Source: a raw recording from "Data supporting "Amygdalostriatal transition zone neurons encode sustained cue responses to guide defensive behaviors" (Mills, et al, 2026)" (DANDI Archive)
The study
The authors recorded neurons of the amygdalostriatal transition zone (ASt), between the amygdala and the tail of the striatum, in freely moving mice hearing a reward tone and a shock tone, or in controls with tones and outcomes unpaired. They ask how ASt neurons represent threat and reward cues and how this relates to defensive behaviour.

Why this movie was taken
It is one routine trial of many (imaged trial 16 of 31), not chosen for its content, from unpaired control male Drd1a-Cre mouse 6885. The tone is the control counterpart of the reward tone. A head-mounted one-photon Miniscope images a calcium indicator (not named) in Drd1a-expressing neurons; it brightens with activity. Left: fluorescence, mostly out-of-focus glow. Right: local change from baseline, smoothed, diffuse background subtracted; active cells would be bright spots, paired light and dark edges are residual motion. The clip lasts 21.06 s, 159 frames about 0.13 s apart, two raw frames averaged in each; motion-corrected by the authors. Tone from 8.0 s (nominally 10 s); reward port 7.6-7.8 and 10.2-10.7 s; shock or reward deliveries not logged. The change panel's range is narrow (-0.1 to +0.8 raw units), so noise is visible. No scale.

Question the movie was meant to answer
Does local fluorescence change in any cells during this trial, and if so, where and when relative to the tone and the mouse's movement?

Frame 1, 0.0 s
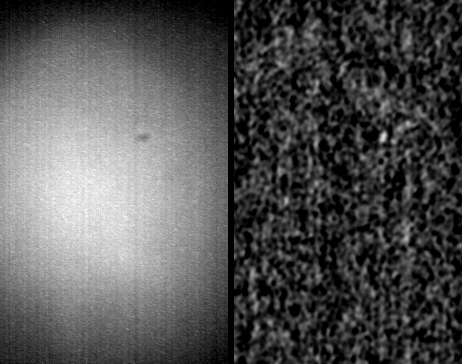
The cells being filmed are Drd1a-expressing neurons of the amygdalostriatal transition zone, imaged in an awake, moving mouse. In striatal tissue generally, D1-type neurons are GABAergic projection cells that sit near a hyperpolarised resting potential and fire sparsely until convergent excitatory input, with dopamine tuning their excitability, drives them to spike. Spiking opens voltage-gated calcium channels, and the indicator brightens within a fraction of a second and fades more slowly, so each transient is a smoothed report of a burst. In this unpaired mouse the tone should carry little information about reward, so the trial asks whether these neurons respond to the sound itself, to movement or port visits, or not at all.

Eight seconds before the tone, no neuron can be identified as active, although the mouse is running (about 290 camera pixels/s over the first second). Baseline fluorescence is a broad glow, probably pooled from out-of-focus cell bodies and neuropil, with no resolved somata. The strongest bright spot lies beside a dark patch and flanks the fixed dark speck. That speck sits at the same place in a recording from another mouse, so it belongs to the microscope, and the pair means that motion correction displaced this frame rather than that a cell fired. Weak or out-of-focus activity could be hidden.

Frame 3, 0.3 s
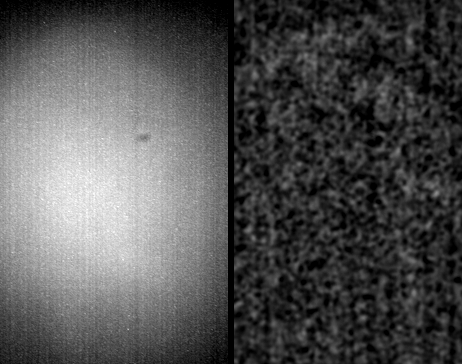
The Drd1a neurons still show no identifiable activity in these first 0.3 s, well before the tone. The bright spot beside the speck disappears together with its dark partner within one frame, about 0.13 s. A spike-driven calcium signal would normally outlast that, because calcium clearance and indicator unbinding usually take several hundred milliseconds in neurons. The speck also moves very slightly. Because it belongs to the microscope, its movement shows that the motion correction applied a different shift, not directly how far the brain moved.

The mottling weakens across the whole field in the same step and then stays low. Neurons spread through the tissue would not be expected to fall silent so abruptly. The change signal is averaged over three frames, and the first frame has fewer neighbours to average with, so this is image noise rather than a drop in firing. A faint, broad brightening just beside the speck persists in all three frames; it could be an out-of-focus cell with steady calcium, but it is too weak and unchanging to call a transient.

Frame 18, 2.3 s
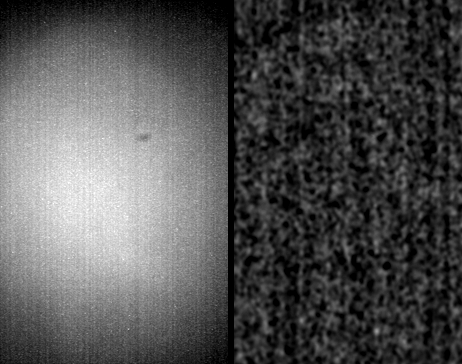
The Drd1a neurons remain without an identifiable, cell-sized calcium transient through 2.3 s, still more than five seconds before the tone. The small bright grains change place from frame to frame, whereas a burst in one cell should hold its position while its calcium is cleared. One faint, broad patch does hold its place, toward the side edge of the glow beyond the speck: it is strongest near 0.9 s, then weaker. It could be an out-of-focus cell or neuropil with raised calcium, or simply uneven background. The faint brightening beside the speck fades over about the first second, which makes steady calcium there unlikely.

The pooled glow itself brightens between about 1.2 and 1.8 s, by less than 1%, while the mouse slows from about 290 to 145 camera pixels/s. Shared neuropil activity could do this, but the dim corner of the field brightens too, so stray light or illumination probably contributes. The speck shows a small displacement at 1.9-2.0 s, meaning the alignment changed; outside that moment this stretch is a useful reference for the tone.

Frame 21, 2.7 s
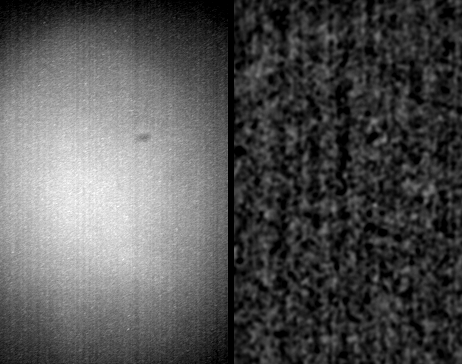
The Drd1a neurons still show no identifiable calcium transient through 2.7 s, more than five seconds before the tone. One small spot stands out slightly at 2.5 s but is gone a frame later, too brief for the calcium decay expected after a burst.

What changes is the alignment of the image. At 2.7 s a weak light-dark pair returns at the speck and the fine texture of the raw image turns oblique, as if the correction were compensating for a shift of the brain. The mouse is moving only moderately, at about 95 camera pixels/s, so a strong jolt is not evident. The straight dark streak appearing then is unlikely to be silenced neurons or a blood vessel: it runs parallel to the sensor's column pattern, which motion correction can displace. Any brightening at the speck or along the columns therefore needs another explanation excluded before it counts as activity. The faint patch toward the side edge of the glow remains at its place, too weak to call a transient.

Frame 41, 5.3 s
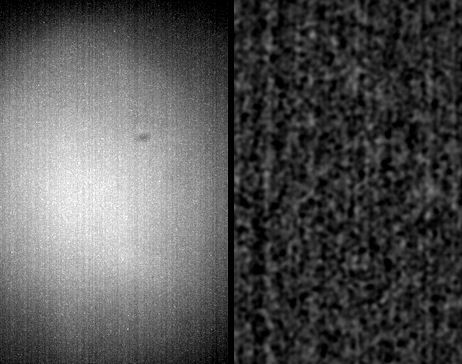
The Drd1a neurons give no convincing calcium transient up to 5.3 s, nearly three seconds before the tone. A small spot at 4.4 s barely exceeds the mottling and is gone by 4.9 s, so it cannot be separated from noise.

The faint patch toward the side edge of the glow is a better candidate, because it recurs at one place: it sinks almost into the mottling near 4.2 s and recovers by 4.9-5.3 s. A deep cell or neuropil with fluctuating calcium could do that. However, the pooled glow dips and recovers over nearly the same time, by about 0.4%, so the patch may only be following a shared change in light, focus or neuropil. The mouse is meanwhile slowing, from about 200 to 60 camera pixels/s.

The alignment shifts slightly at 4.9 s, when a light-dark pair reappears at the speck, then settles by 5.3 s without any clear cellular response.

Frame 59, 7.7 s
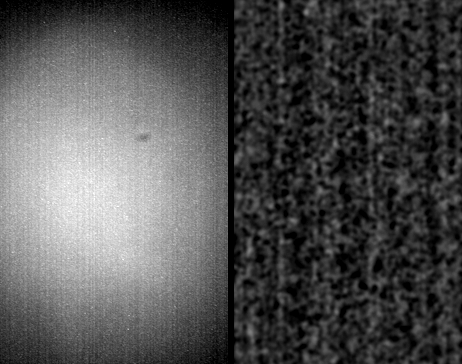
The Drd1a neurons still show no clear calcium transient through 7.7 s, just before the tone. The mouse runs at about 250 camera pixels/s until roughly 6.3 s, then slows to about 40 before entering the reward port at about 7.6 s. Neurons driven by the run or the approach could have brightened beforehand, but none does so convincingly. A response to the entry itself would have had only about 0.1 s to develop, so this frame cannot rule one out.

The pooled glow instead declines, by about 0.7% between 5.3 and 6.9 s, as the mouse slows. Falling neuropil activity could contribute, but so could blood volume, illumination or focus. The side patch I was following stays at its place and fades to a trace by about 6.8 s. At 6.9 s brighter grains appear beside it while the fine texture turns oblique, as at the earlier alignment shifts, so displacement explains them better than co-active neighbours. The streaks at 7.3 and 7.7 s follow the sensor columns and probably do not report firing.

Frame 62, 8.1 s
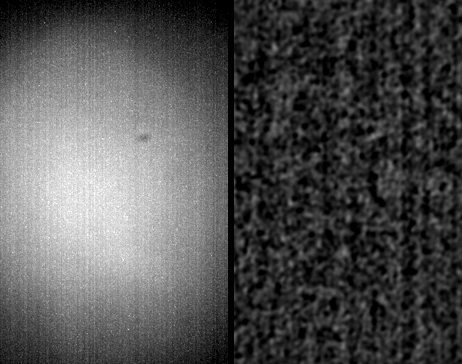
The Drd1a neurons show no identifiable calcium transient as the mouse leaves the port at about 7.8 s and the tone starts at 8.0 s. About half a second has now passed since port entry, long enough for a strong burst at entry to have brightened a cell with most calcium indicators, yet no cell-sized spot builds up. The brief visit therefore evoked no large response here, though weak or deep firing could be missed.

The tone is only about 0.1 s old. In the tail of the striatum of naive mice, D1-type neurons respond to sound with a mean latency of about 15 ms (PMC9532017), but the indicator lags behind spiking, so this frame cannot settle whether these neurons respond.

A faint broad patch near the speck stands out at 8.1 s, but it is already hinted at 7.9 s, so tone-driven firing is a poor explanation. The short bright streak appearing with it lies on the speck itself, which belongs to the microscope, so it marks a slight alignment shift and not activity.

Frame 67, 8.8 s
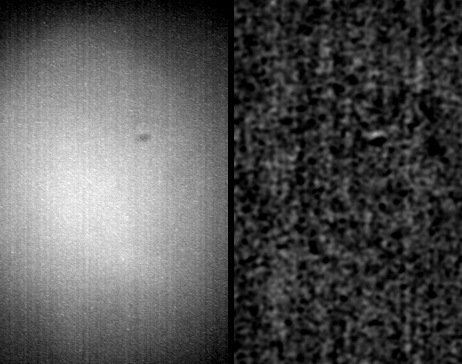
The Drd1a neurons show no convincing cell-sized transient in the first 0.8 s of the tone, but their pooled glow brightens. It rises by about 0.5% between 8.3 and 8.8 s, across most of the tissue, as the mouse almost stops (about 9 camera pixels/s from 8.4 to 9.5 s, its slowest of the trial so far). A weak response shared by many neurons or their neuropil would look like this. It is no larger than the swings before the tone, though, and only restores the level of 5.3 s, so blood volume, focus or illumination fit as well.

A strong, synchronous burst would have left cell-sized spots that hold their place, and none does. Silence cannot be read simply as the tone being meaningless: in the tail of the striatum, naive D1-type neurons showed no response to a tone, but did after the tone was explicitly unpaired from shock and came to signal safety (PMC12139847).

The side patch is distinct again at 8.5 s, as it was before the tone. A light-dark pair at the speck from 8.7 s marks an alignment shift; with the mouse nearly still, fast running is not its cause.

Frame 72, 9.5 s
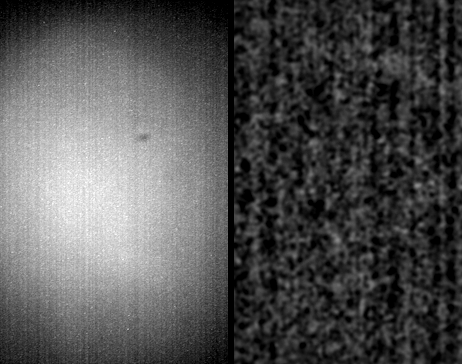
The Drd1a neurons still give no clear calcium transient 1.5 s into the tone. A strong onset burst, or a sustained response that drove repeated firing, should by now have built up calcium in fixed, cell-sized spots, so a large tone response looks unlikely on this trial; weak or deep firing could still be missed.

The best candidate is the side patch, which is at its clearest for some seconds at 9.1-9.3 s and then weakens without vanishing. Because it was raised at the same place before the tone, the sound need not be the cause; a deep cell with fluctuating calcium and uneven background remain open. A small spot within the bright glow at 9.2-9.5 s barely exceeds the mottling and does not grow, so noise is as likely as weak firing.

The mouse is almost still, at about 9 camera pixels/s, so these changes do not accompany running. The light-dark pair at the speck persists at 8.9 s and is nearly gone by 9.1 s, as the alignment returns. A faint brightening along the dim edge of the field, begun near 8.6 s, outlasts it, so a slower optical change such as focus may be starting.

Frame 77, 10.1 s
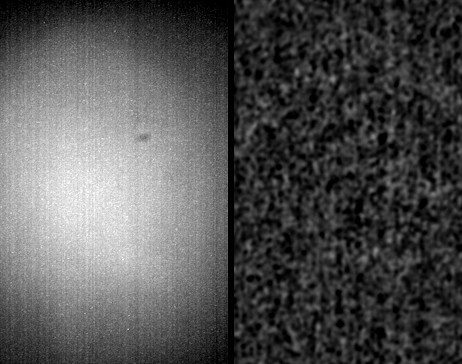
The Drd1a neurons still show no clear calcium transient 2.1 s into the tone, so neither a large onset response nor strong calcium build-up from sustained firing is evident on this trial. The spot I flagged as possible weak firing at 9.2-9.5 s is at most a trace at 9.6 s and is lost in the mottling by 9.7 s. It never rose clearly before fading, so noise is now the better explanation, though a very weak burst remains possible.

A different part of the glow, across from the dim edge, begins to brighten faintly from about 9.7 s and is clearest at 10.0 s; a small spot within it holds for two frames. This is slow and barely above the mottling, so it is a candidate for weak pooled activity at most. The side patch is still present.

The mouse is slow, averaging about 60 camera pixels/s from 9.5 to 10.5 s, and it re-enters the port at 10.2 s; any approach recruits no strong activity. A dark spot at the speck at 10.1 s shows a small alignment shift. These frames are a useful baseline for the entry.

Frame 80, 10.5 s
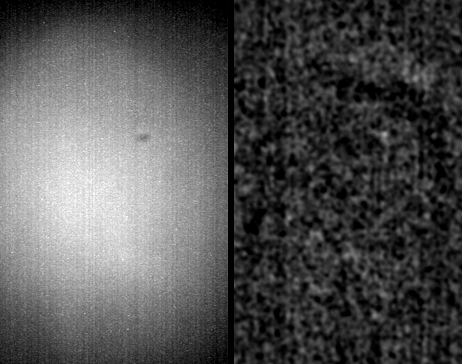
The Drd1a neurons show no clear calcium transient in the first 0.3 s after the mouse enters the port at 10.2 s. A faint brightening across the glow from the dim edge, already hinted before entry, dips at 10.3 s and strengthens again by 10.5 s, so it does not begin with the entry. The side patch that had been visible on and off since the start now begins to weaken.

At 10.4 and 10.5 s a bright spot replaces the dark one at the speck's edge. The speck belongs to the microscope, so this shows the alignment shifting, perhaps as the animal positions its head or licks, neither of which is visible here; its body is nearly still.

The broad brightening along the dim edge, present weakly since before the visit, strengthens at 10.5 s, and a dark band now forms on its inner side. Co-active deep cells or neuropil could brighten such a region, but it is far from cell-shaped, and the dark band favours a change in focus or a displacement of uneven background. A response to the port could still be developing; outlasting the optical change would favour calcium.

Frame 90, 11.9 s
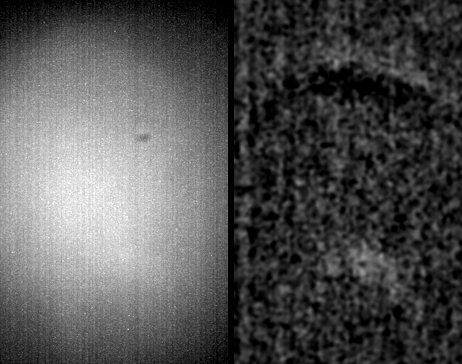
The Drd1a neurons may be producing a sustained calcium signal, but as a broad patch rather than a resolved cell. The patch lies across the glow from the dim edge and grows in two steps: one at 10.5-10.8 s, spanning the mouse's stay in the port and its exit at 10.7 s, then, after nearly a second as a steady haze, another from 11.6 s that makes it brightest at 11.9 s. The fluorescence itself rises there. Pooled firing of deep cells or neuropil, perhaps linked to licking, an outcome or withdrawal, could produce that, though none of these is recorded here. The mouse is still slow, about 60 camera pixels/s until 11.6 s.

An optical cause competes. A dark arc with a bright rim near the dim edge deepens in the same two steps, suggesting a focus change or displaced background. The light-dark pair at the speck until 11.2 s reports only the applied alignment, which cannot reveal a focus change.

The side patch, visible on and off since the start, sinks into the mottling between about 10.2 and 11.6 s. Falling calcium in a deep cell could do this, but so could the same optical change.

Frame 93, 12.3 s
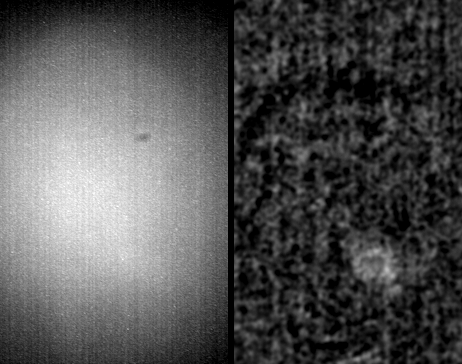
The Drd1a neurons now give the strongest candidate for a calcium signal so far, about 4 s into the tone and 1.3-1.6 s after the mouse left the port. The patch condenses into a rounder spot that is brightest at 12.1 s, about 1.2% above the earlier glow and nearly a fifth as wide as the imaged field. That breadth does not exclude a deep neuron or small group: in another mouse of this dataset a round patch of similar size rose within about 0.3 s, halved in about 1 s and had no comparable arc. Here the rise took about 1.6 s, slow for one burst, though staggered firing could stretch it. The dim centre is probably noise.

The dark arc is deepest at 12.0-12.1 s, just when the patch peaks, and remains deep at 12.3 s. A dark area also forms beside the patch and ripples appear at the opposite edge. Peaking together points to a shared optical cause, such as a focus change, which the absence of a strong light-dark pair at the speck cannot exclude. The mouse is only starting to speed up, so the rise precedes its fast run. The delay makes a direct tone-onset response unlikely.

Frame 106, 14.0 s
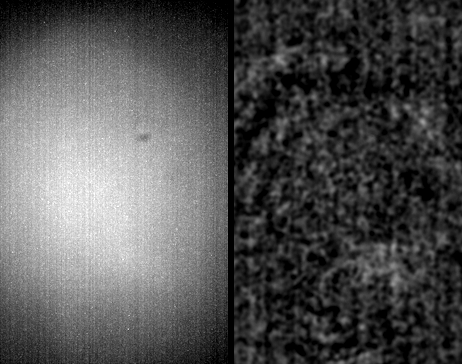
The candidate calcium signal in the Drd1a neurons settles onto a plateau rather than decaying. The patch drops from its 12.1 s peak to about two thirds of that rise by 12.7 s, then holds nearly constant in the same place until about 13.8 s, and is somewhat weaker at 14.0 s. Calcium clearance after a single burst would give a continuous decline, so if this is neural, firing must have continued for over a second, probably in an out-of-focus cell or small group.

The dark arc follows almost the same course: it eases slightly from its deepest point, then persists to 14.0 s with ripples at the opposite edge. That parallel supports a held focus change or displacement of the tissue as well as it supports calcium. The speck reports only the alignment, which shows a brief shift at 13.7 s.

The mouse is now running fast, at about 340 camera pixels/s, the highest of the trial so far. Movement-related firing of D1 neurons and a run-related change in focus are both plausible, but the patch had peaked before the fastest running began. No new response to the continuing tone is clear elsewhere.

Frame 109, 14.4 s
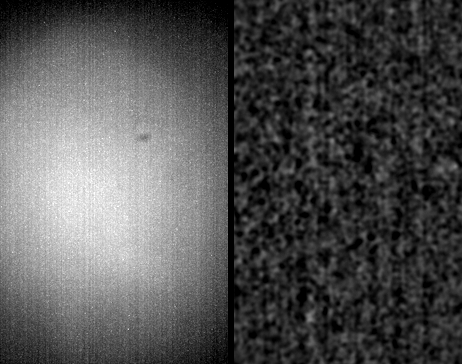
The candidate calcium signal in the Drd1a neurons now looks more like a product of tissue displacement or a focus change than of firing. The patch and the dark arc are both still present at 14.1 s, weaken sharply together at 14.3 s and have almost gone by 14.4 s, with only a trace of the patch left. Calcium clearance from a few neurons would not be expected to erase a distant dark arc on the same schedule, nor to end in about 0.4 s after a plateau of more than a second. The mouse is still running at this point, averaging more than 300 camera pixels/s, so the end of the signal does not mark the end of movement.

A light-dark pair at the speck at 14.1 and 14.3 s, gone at 14.4 s, shows that the applied alignment changes at the same moment, consistent with the brain settling under the lens. A small calcium contribution around 12.1-12.3 s cannot be excluded. Faint spots near two edges of the field last two or three frames but are too weak to call activity, so 6.4 s into the tone no response is established. The side patch, lost since about 11.6 s, does not return clearly as the arc goes.

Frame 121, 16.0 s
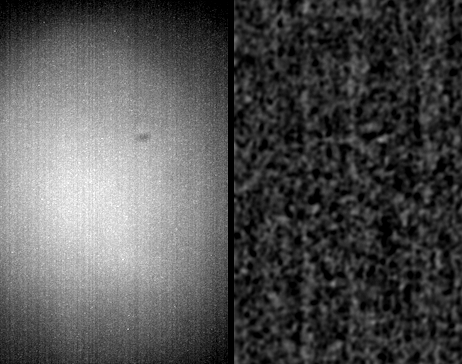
The Drd1a neurons show no identifiable calcium transient between 14.4 and 16.0 s, so eight seconds into the tone there is still no established response. The faint edge spots from my last note do not persist, which makes weak noise their likeliest source. The mouse slows over this stretch, from more than 300 to about 180 camera pixels/s and then lower, without recruiting a visible cell.

The alignment shifts one way and then the other. At 14.9 s the speck has a bright side and a dark side; the pair is absent at 15.2 s, and by 16.0 s it is back with its sides reversed. A bright spot holds its place from 15.5 to 16.0 s, as a firing cell's would, but it lies on the edge of the speck, which belongs to the microscope, so the applied shift explains it better.

Neither the broad patch nor the dark arc returns during these small sideways shifts. The 10.5-14.3 s episode therefore probably involved a different displacement, such as a focus change, though some calcium contribution remains possible. The side patch stays dim even with the arc gone, so its loss is not simply part of that episode.

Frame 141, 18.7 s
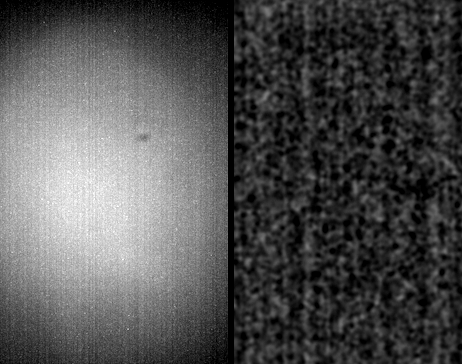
The Drd1a neurons show no identifiable calcium transient through the last two seconds of the tone or the first 0.7 s after its nominal end at 18.0 s. A strong burst at tone offset should have begun to brighten fixed, cell-sized spots by 18.3 s and still be visible at 18.7 s, and none appears. A faint spot at 17.9-18.0 s is gone by 18.3 s and barely exceeds the mottling. The mouse, slow until about 17.9 s (45 camera pixels/s), then speeds up to about 260, so any activity here could belong to movement as much as to tone offset.

What does change is a loss of light. The pooled glow falls by about 0.3% by 18.4 s, and a dark area at 18.3-18.7 s lies at the site of the side patch that was bright before 10 s. Lower calcium in a deep cell or neuropil there is possible, but a faint bright rim at 18.7 s suggests an optical change instead.

A bright spot at the speck's edge returns at 16.7-17.2 s and again near 17.9 s. Since the speck belongs to the microscope, this is a small alignment shift and not a transient.

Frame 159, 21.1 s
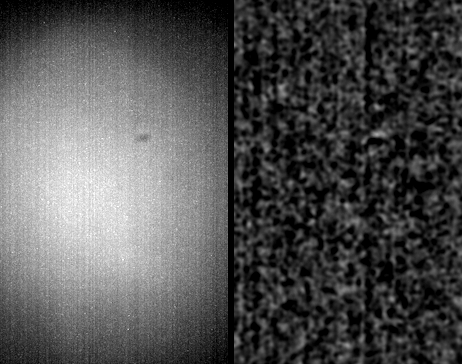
The Drd1a neurons show no established calcium transient from 18.7 to 21.1 s, so neither a strong offset response nor a strong late response to the tone can be claimed. The mouse runs at about 210 camera pixels/s until roughly 20 s and then slows to 70. As it slows, a faint round patch in the glow beyond the speck begins to rise after about 20.3 s and is still present when the clip ends. A rise that holds its place is what a deep active cell would give, but its contrast only just exceeds the mottling and its decay is not recorded.

The dark band toward the side edge, with a smooth brightening beyond it, is most distinct at 19.5 s and no longer recognisable by 19.9 s, so a brief optical change fits better than local silencing. The speck's edge brightens at 19.6-20.0 s and a pair appears at 21.1 s, both alignment shifts. Stronger mottling in the last frame reflects its shorter averaging, not synchronous firing.

Over the trial, the strongest sustained candidate, at 10.5-14.3 s, remains better explained by displacement or focus. That does not show the neurons were silent: weak, sparse or deep firing could go undetected.

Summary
Drd1a-expressing ASt neurons carry a calcium indicator. In striatal D1-type neurons generally, convergent excitatory input drives spikes and spikes admit calcium, so firing should brighten quickly and fade more slowly in place. No such transient was identifiable before the tone, around the first port visit (7.6-7.8 s), at tone onset (8.0 s) or after its nominal end (18.0 s).

The strongest change was a broad patch. Hinted from 9.7 s, before the second port entry (10.2 s), it grew in two steps to a peak at 12.1 s (about 1.2% of the glow), held a plateau and vanished by 14.5 s. A distant dark arc deepened, held and vanished with it, so displacement or a focus change is the better explanation.

A fainter side patch fluctuated until about 10 s, dimmed by 11.6 s and stayed low. Pairs at the speck report the applied alignment, because the speck belongs to the microscope.

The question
Partly. Local fluorescence changes, but no change can be assigned confidently to a cell. At tone onset only the pooled glow rose, by about 0.5% at 8.3-8.8 s, no more than before the tone, while the mouse nearly stopped (9 camera pixels/s). The broad patch rose while the mouse was slow, held while it ran at about 340 and ended while it was still fast; running at about 290 (0-1 s) and 260 (17.9-19 s) brought no such patch. Added test transients of cell size were always found at about 1% of the glow, but mostly missed at 0.6% or less. One trial cannot establish that these neurons do not respond.

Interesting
1. The broad patch outlasts the port visit by over 3 s. In another mouse (6915) a similarly broad round patch rose within 0.3 s and halved in about 1 s, as calcium would; here the rise was slow and the end abrupt. Confidence in a neural part is low. Test: compare all port visits and runs, and record a calcium-independent reference signal.

2. The side patch dims for good after the second port entry, even once the arc has gone. It may be a deep cell or neuropil losing tonic calcium, or slow focus drift. Confidence is low. Test: follow the same site across all 31 trials.

3. No soma is resolved, although cell-like signals appear in other mice of the dataset, including the unpaired mouse K054. Cells here may be sparse, weakly labelled or out of focus. A faint round patch rising after 20.3 s is cut off by the clip's end. Test: extract cells across trials, then check expression and lens placement histologically.

